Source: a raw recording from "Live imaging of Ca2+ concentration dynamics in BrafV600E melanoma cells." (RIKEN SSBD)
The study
The authors ask what triggers Ca2+ transients in mouse tumour cells, used as a proxy for prostaglandin E2 secretion. The archive holds intravital two-photon calcium movies, wide-field movies of cultured cells, and whole-mouse bioluminescence movies of tumour promoter reporters. This is one of the last kind.

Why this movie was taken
To compare reporter output from parental and Gnaq-knockout (lacking the G protein subunit Gαq) subcutaneous BrafV600E melanomas, 4 days after implantation. The tumour cells express Akaluc luciferase from a cAMP-response-element (CRE) promoter. Eight anaesthetised mice lie in two rows of four; which tumour has which genotype is not recorded. Left: reflected light, grey. Right: bioluminescence of the same field, black through red and yellow to white. The substrate AkaLumine was injected intraperitoneally before imaging, exact delay unknown. Light depends on substrate delivery and clearance as well as reporter amount. 45 frames, one every 60 s, 0 to 44.0 min. Contrast is fixed within each panel; pixel size is unknown. Cells are not resolved, and isolated specks are camera noise.

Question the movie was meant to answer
Does CRE reporter light differ between parental and Gnaq-knockout tumours, and how does each signal behave over the recording?

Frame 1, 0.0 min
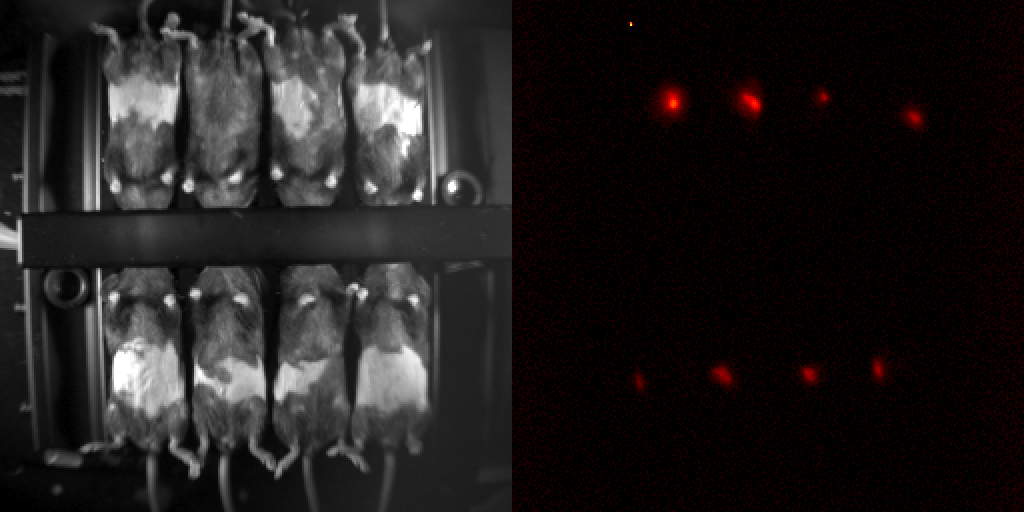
Each mouse carries a four-day-old subcutaneous BrafV600E melanoma whose cells make Akaluc luciferase when cAMP signalling, classically through PKA and CREB, activates the CRE promoter. From other work, Gαq activates phospholipase Cβ, and the resulting IP3 releases stored Ca2+. That Ca2+ can activate phospholipase A2, freeing arachidonic acid for prostaglandin E2 synthesis; in kidney epithelial cells a designer Gq receptor drives this route through EP2 and EP4 to PKA in neighbouring cells (PMC10945702). Losing Gαq might therefore lower CRE output. Ca2+-dependent kinases can also activate CREB, so the reporter is not specific to PGE2.

Light further requires AkaLumine to pass from the peritoneum into blood and tumour, where Akaluc oxidises it using ATP and oxygen. Luciferase accumulates over hours, so changes over minutes would more likely follow substrate supply than new transcription.

Already, all eight tumours emit light, one compact focus on each animal's back, so substrate has reached every tumour and each contains active luciferase. Two neighbouring tumours in one row are by far the brightest. The other two in that row are no stronger than the better tumours of the opposite row, where the first tumour is the faintest of all. These differences could reflect promoter activity, tumour cell number, depth, perfusion, overlying pigment and fur, or how far each tumour has filled with substrate. With genotypes unassigned, they cannot yet be credited to Gαq.

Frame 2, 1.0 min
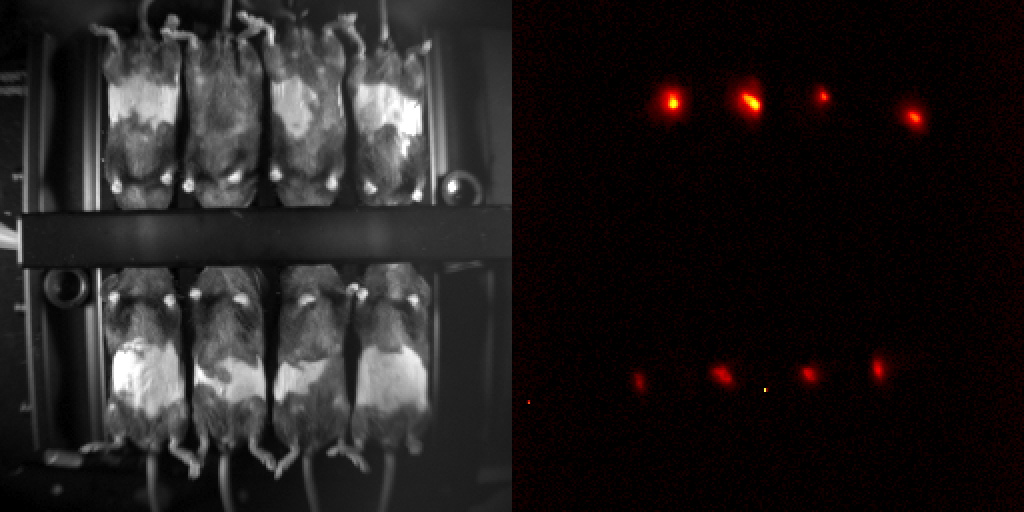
AkaLumine is probably still pouring into the tumours of both rows, feeding more substrate to Akaluc that is already there. Every tumour brightens within this minute: light rises roughly three- to sixfold across the brighter row, including the small third tumour, and about two- to threefold across the opposite row, where the smaller absolute gain is easy to miss. A minute is too short for new cAMP signalling to be transcribed, translated and accumulated as this much extra luciferase, so a rise shared by all eight animals supports substrate supply as the fast variable.

The light grows in place around the same foci, as expected if blood is delivering substrate to fixed tumour masses. The second tumour in the brighter row gains a broad bright core and already passes its neighbour, so the starting ranking was partly a snapshot of unequal filling.

Most of the visible contrast between rows comes from different starting light, since more active Akaluc, or less light lost in tissue, turns the same substrate rise into a larger gain. The somewhat steeper fractional rise in the brighter row could come from injection order, absorption or perfusion. A genotype effect cannot be separated from these yet.

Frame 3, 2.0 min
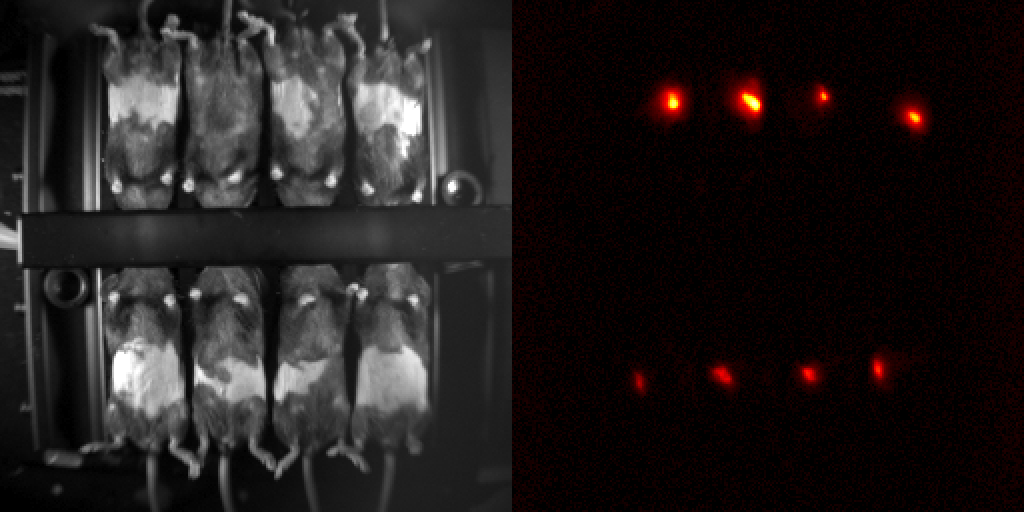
AkaLumine supply to the tumours is probably still rising steeply. In the brighter row the far-end and third tumours, which had lagged, each gain more than 80 per cent in a minute, the second about 65 and the first about 35. The second tumour extends its lead over its neighbour, so each mass is filling with substrate at its own pace.

The opposite row is filling just as actively: its tumours gain roughly 45 to 90 per cent, although their dimness makes the change look slight. That argues against the idea that only one row is filling. Where substrate is below saturation, light scales roughly with active Akaluc times substrate, so the same fractional rise adds little light to a dim tumour and much to a bright one. The row contrast in brightness therefore more likely reflects enzyme amount or light loss through tissue than injection timing. Comparing each tumour with its own later peak would help separate these; the raw gain cannot reveal Gαq's effect.

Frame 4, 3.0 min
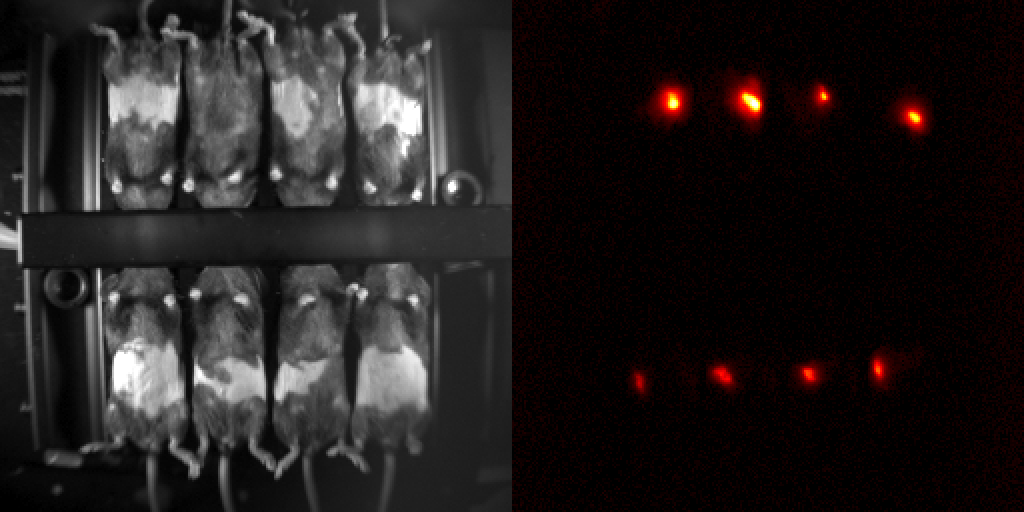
AkaLumine is probably still accumulating in the tumours, more slowly than a minute ago but at a similar fractional pace in both rows. The third and far-end tumours of the brighter row gain about a third, its first tumour about a quarter, and all four in the opposite row gain a quarter to two fifths. In the opposite row the third tumour now passes the second, so ranks among the dimmer tumours are still shifting as they fill. Every focus keeps its place, so the same enzyme-bearing masses appear to be turning over more substrate, with no new region switching on.

The matching fractional rise fits a common supply process acting on different amounts of detectable Akaluc, though it does not exclude small differences in injection time. The second tumour's core has reached the top of the display range, so its further gains will look like spreading and will be underestimated. None of this yet tests whether loss of Gαq lowers CRE output.

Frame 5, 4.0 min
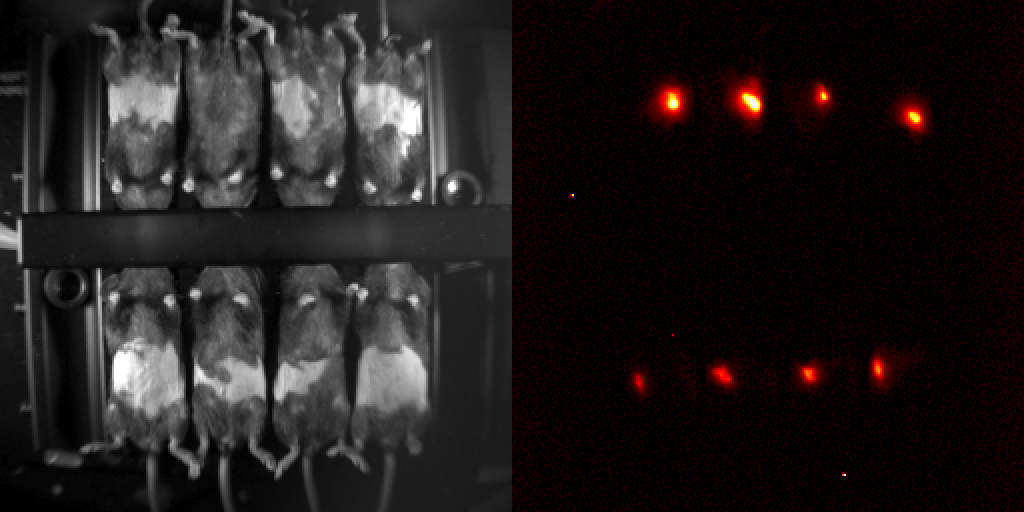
AkaLumine supply to the tumours is slowing but probably still clearly exceeds its loss, because light keeps rising over this minute in both rows. The opposite row gains most in proportion, each of its tumours strengthening by about a fifth to just under a third, and the small third tumour of the brighter row gains about a quarter. The first and far-end tumours of that row rise by about 15 per cent. The surrounds strengthen too and are most simply light scattered by skin and tissue around each tumour, since tumour cells could not spread that far in a minute.

The second tumour's core is at the top of the display range, and the first tumour's has just reached it, so their apparent slowing is partly a limit of the display. The dimmer tumours have room to brighten and still show a real deceleration from the first two minutes, but no balance yet. The tumours that started dimmest now rise fastest in proportion, as expected if they are filling later. The persistent difference between rows still cannot be assigned to Gαq.

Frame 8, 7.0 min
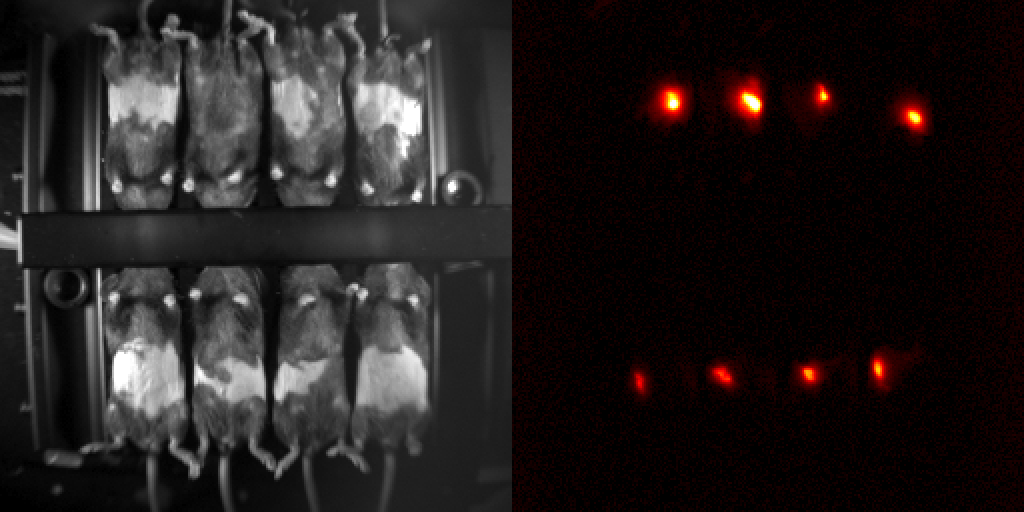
AkaLumine supply to the tumours probably still exceeds its loss, because light goes on rising over these three minutes, now by roughly 5 to 15 per cent a minute where the first two minutes brought far more. In the opposite row the first and end tumours gain about half, the third about two fifths and the second about a fifth. In the brighter row the small third tumour gains about a third and the far-end tumour about a quarter. The first and second cores are at the display limit, so only their broadening surrounds show that they too continue to gain. The tumours are approaching a maximum at different speeds, the second of the opposite row ahead of its neighbours.

A very faint glow also becomes easier to see on the body around the small third tumour and beside the opposite row's end tumour. It is probably tumour light scattered through skin and fur; weak luminescence from AkaLumine in normal tissue, reported for liver (PMC7660630), is another possibility.

The brighter row stays ahead as the fast rise fades, so unequal early filling alone is a less likely cause. Enzyme amount, perfusion and tissue depth remain candidates, and Gαq's contribution is still untested.

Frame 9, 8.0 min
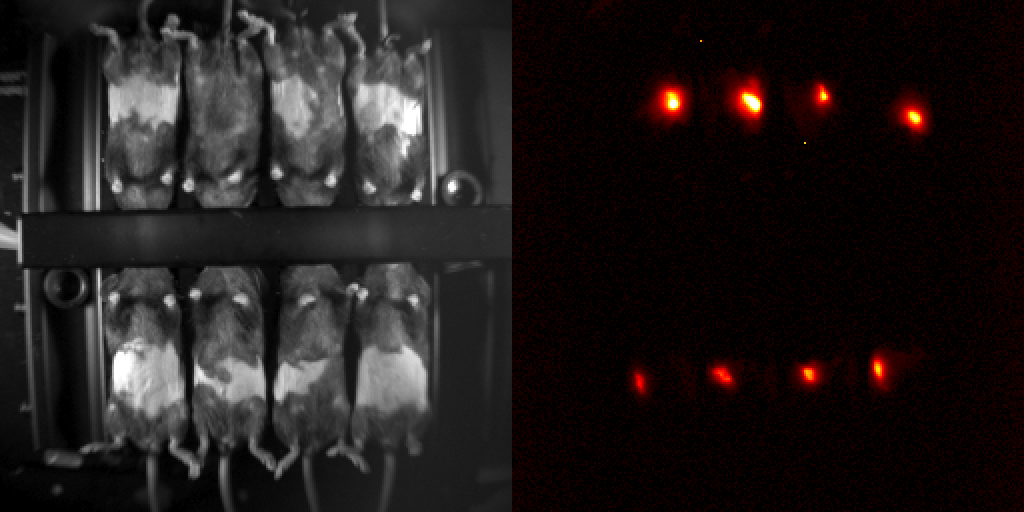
AkaLumine supply and loss are coming close to balance in the tumours, but not in all at once. Over this minute the brighter row's far-end tumour is level, while the opposite row's first and end tumours still gain about a tenth and the small third tumour about 6 per cent. Tumours with less light and later filling are therefore still taking up substrate when others have stopped gaining. The brighter row's first and second cores are at the display limit and say little.

The faint body glow around the small third tumour is clearer by more than that tumour's core has gained, while the glow beside the opposite row's end tumour does not follow its tumour's rise. Light scattered from a tumour should rise and fall with it, so scatter from the nearest focus may not be the whole explanation. The change is too small to decide yet.

The second mouse in the brighter row lacks the pale exposed patch seen on the others, yet its tumour is the brightest. Dark fur or pigmented skin probably absorbs some of its light, so covering alone cannot explain the ranking, and this tumour's true output may be underestimated.

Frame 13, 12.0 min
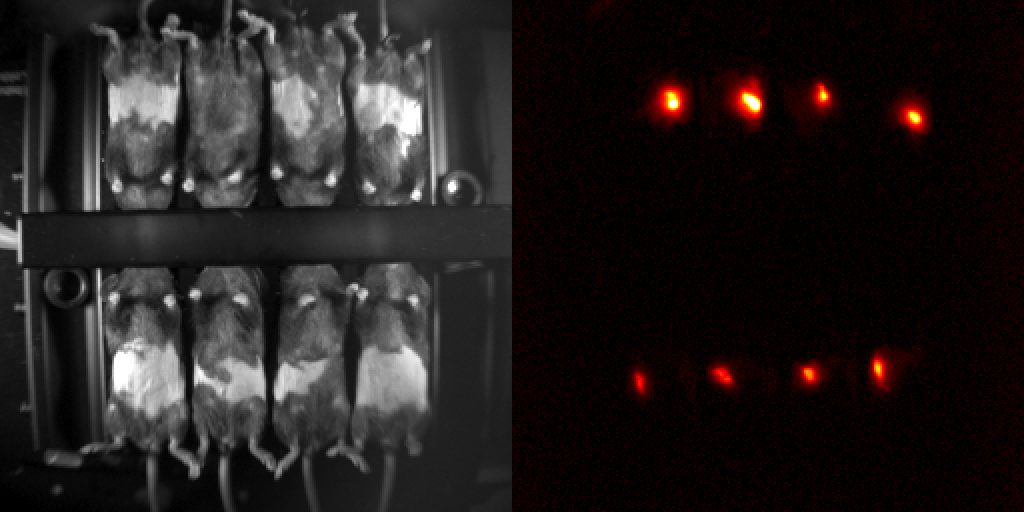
The tumours are passing their maxima at different times, so AkaLumine supply and loss are near balance for the group but not for each animal. Over these four minutes the opposite row's second and third tumours lose about a tenth, a first real decline, most likely from falling substrate since Akaluc would probably not be lost so quickly. The brighter row's far-end tumour is level or just below its best. In contrast, the opposite row's first tumour and the brighter row's small third tumour each gain about 15 per cent, and the opposite row's end tumour is near its maximum. The first and second cores in the brighter row are at the display limit, so their steadiness says less.

The faint body glow around the small third tumour has stopped growing although that tumour's own light rose. This weakens scatter from that tumour as the whole source. Light from the brighter neighbouring mouse reflected off the facing flank, as described between adjacent mice elsewhere (PMC10533401), and substrate luminescence in normal tissue are alternatives.

Because the maxima are staggered, comparing tumours at one minute favours whichever has filled; each tumour's own peak is fairer. The light still reports Akaluc built up over previous hours, so brief Ca2+ or PGE2 pulses would be averaged out, and Gαq's role remains unassigned.

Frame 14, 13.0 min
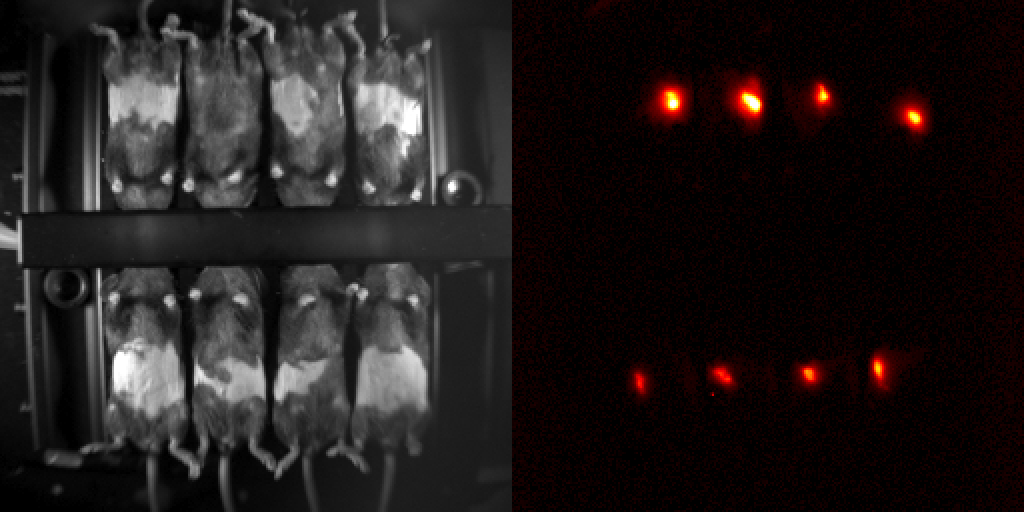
The tumours change little over this minute, with AkaLumine supply and loss probably close to balance in most of them. The exception is the brighter row's small third tumour, which gains about 7 per cent as its light spreads outward from an almost unchanged core. Its outer parts are probably still filling with substrate. The far-end and second tumours of that row are perhaps 3 per cent lower, close to frame-to-frame variation, and the second's core is still at the display limit. In the opposite row, the second tumour stays at its lowered level and drifts slightly further down, its first may still gain a little, and the other two hold.

The faint body glow around the small third tumour and beside the opposite row's end tumour is still just visible, with no growth to match the third tumour's gain.

The stable part of the differences between tumours most likely reflects active Akaluc, tumour size, perfusion and light loss through tissue, with any Gαq effect still hidden among them.

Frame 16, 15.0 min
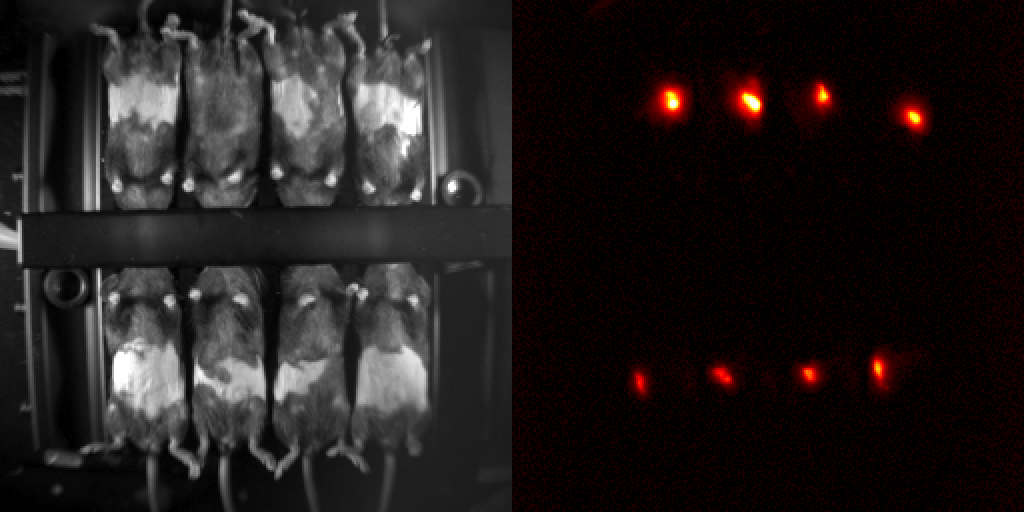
AkaLumine supply has fallen behind its loss in most tumours. In the opposite row the second and end tumours lose about a tenth of their light in two minutes and the third about a fifth, while only the first barely changes. The brighter row is turning too: its far-end tumour loses about 5 per cent, and the second tumour's surrounds also weaken although its core is still at the display limit. The small third tumour keeps gaining, against the trend.

Substrate clearance is the likeliest cause of the shared decline, because the tumours keep their place and Akaluc is unlikely to disappear this quickly. The opposite row's third tumour drops mostly within the last minute and dims evenly across its whole focus, too sudden for clearance alone; a small change in posture or in the tissue over it is more likely.

A difference in enzyme amount alone would scale the curves without shifting their timing, provided substrate stays below saturation and tumour consumption is small. The staggered turns therefore say more about AkaLumine delivery and clearance in each animal than about Gαq or cAMP signalling.

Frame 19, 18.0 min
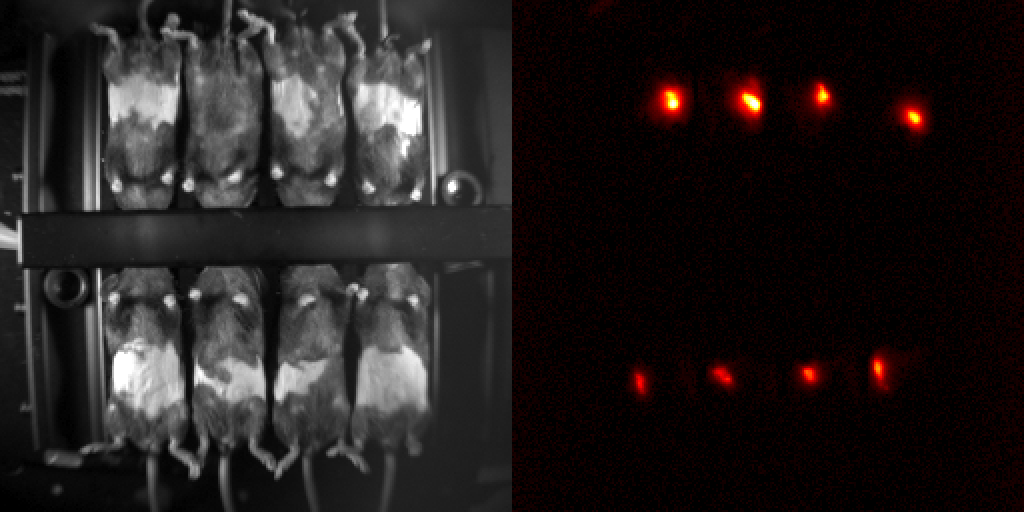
AkaLumine loss now outpaces supply in both rows. Over these three minutes the opposite row's second and end tumours lose about 15 per cent and its third about a tenth. In the brighter row the far-end tumour loses about a tenth, and the first and second lose a similar share even though parts of their cores remain at or near the display limit. These steps run in the same direction as the previous interval and exceed frame-to-frame variation, so the decline is real and shared. Two tumours escape it: the opposite row's first, which had filled slowly, is nearly level, and the brighter row's small third tumour gains about 6 per cent.

Falling substrate is still the simplest cause, but other limits on the reaction could contribute. Anaesthesia can reduce blood flow and body temperature, and volatile anaesthetics can inhibit firefly luciferase directly (PMC3254645); oxidised product can inhibit luciferases too. These would dim a tumour without any change in CRE activity.

The first tumour of the brighter row now has a second, tailward lobe, because that part has held its light while the main core fades. Parts of one tumour are therefore losing light at different speeds. None of this reveals anything yet about Gαq.

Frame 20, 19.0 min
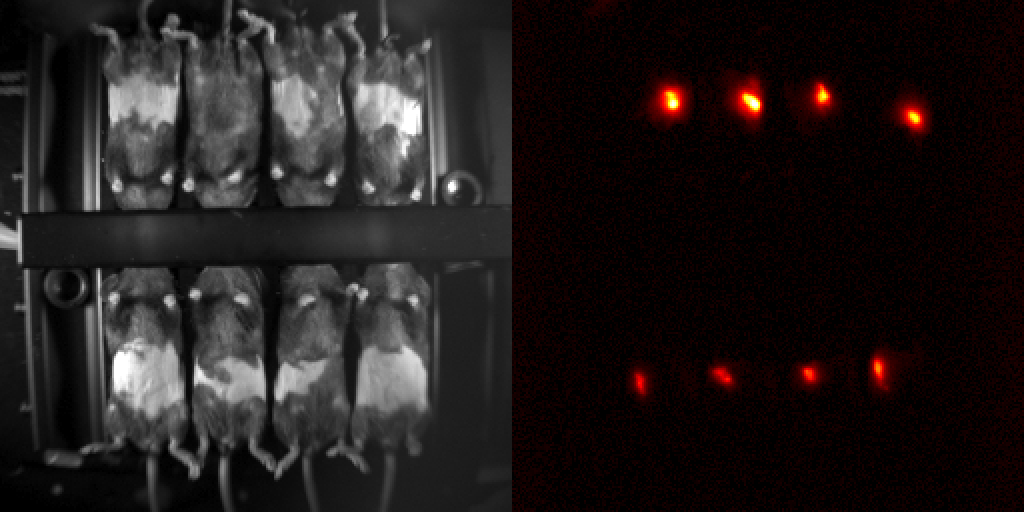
The tumours continue to lose light slowly, with AkaLumine clearance probably still ahead of supply. Over this minute the brighter row's second tumour and the opposite row's second and end tumours drop about 5 per cent each, and the first and far-end tumours of the brighter row drop 2 or 3 per cent. A single step of this size is close to frame-to-frame variation, but it runs in the same direction as the previous three minutes and therefore supports the decline. The brighter row's third tumour and the opposite row's first are level.

The opposite row's third tumour falls by about 15 per cent, again as a sudden step. Its output has jumped up and down over recent minutes more than any other, so the drop should not be read as faster clearance.

No animal loses its signal abruptly, as a failure of circulation would cause. The persistent contrast between tumours still reflects Akaluc accumulated earlier together with tumour size, perfusion and light loss through tissue, and without genotypes it does not show whether Gαq matters.

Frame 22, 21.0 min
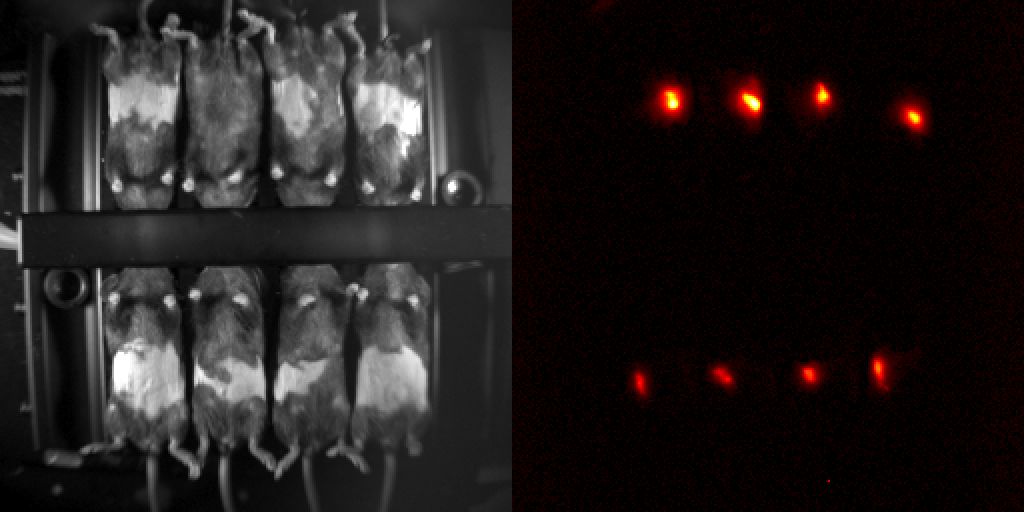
The tumours keep fading as AkaLumine is probably cleared faster than it arrives. Over these two minutes the opposite row's second tumour loses about 12 per cent and its end tumour about 6. In the brighter row the second loses about 9 and the first and far-end about 5. The opposite row's third tumour rebounds by about a tenth, but it has dropped and recovered in steps before, so this does not contradict the decline in its neighbours.

The second tumour's core, long held at the top of the display, has now almost entirely come below it, so its true fall has become visible. The brighter row's small third tumour moves the other way and its core now matches the far-end tumour's, partly because the far-end tumour has dimmed and partly because the third tumour's focus has broadened.

A common fall in substrate explains the decline best, and no tumour shows the sudden loss that failing perfusion or oxygen would give. The slow third tumour probably still receives substrate from the circulation as its outer parts fill. These differences still cannot be assigned to Gαq.

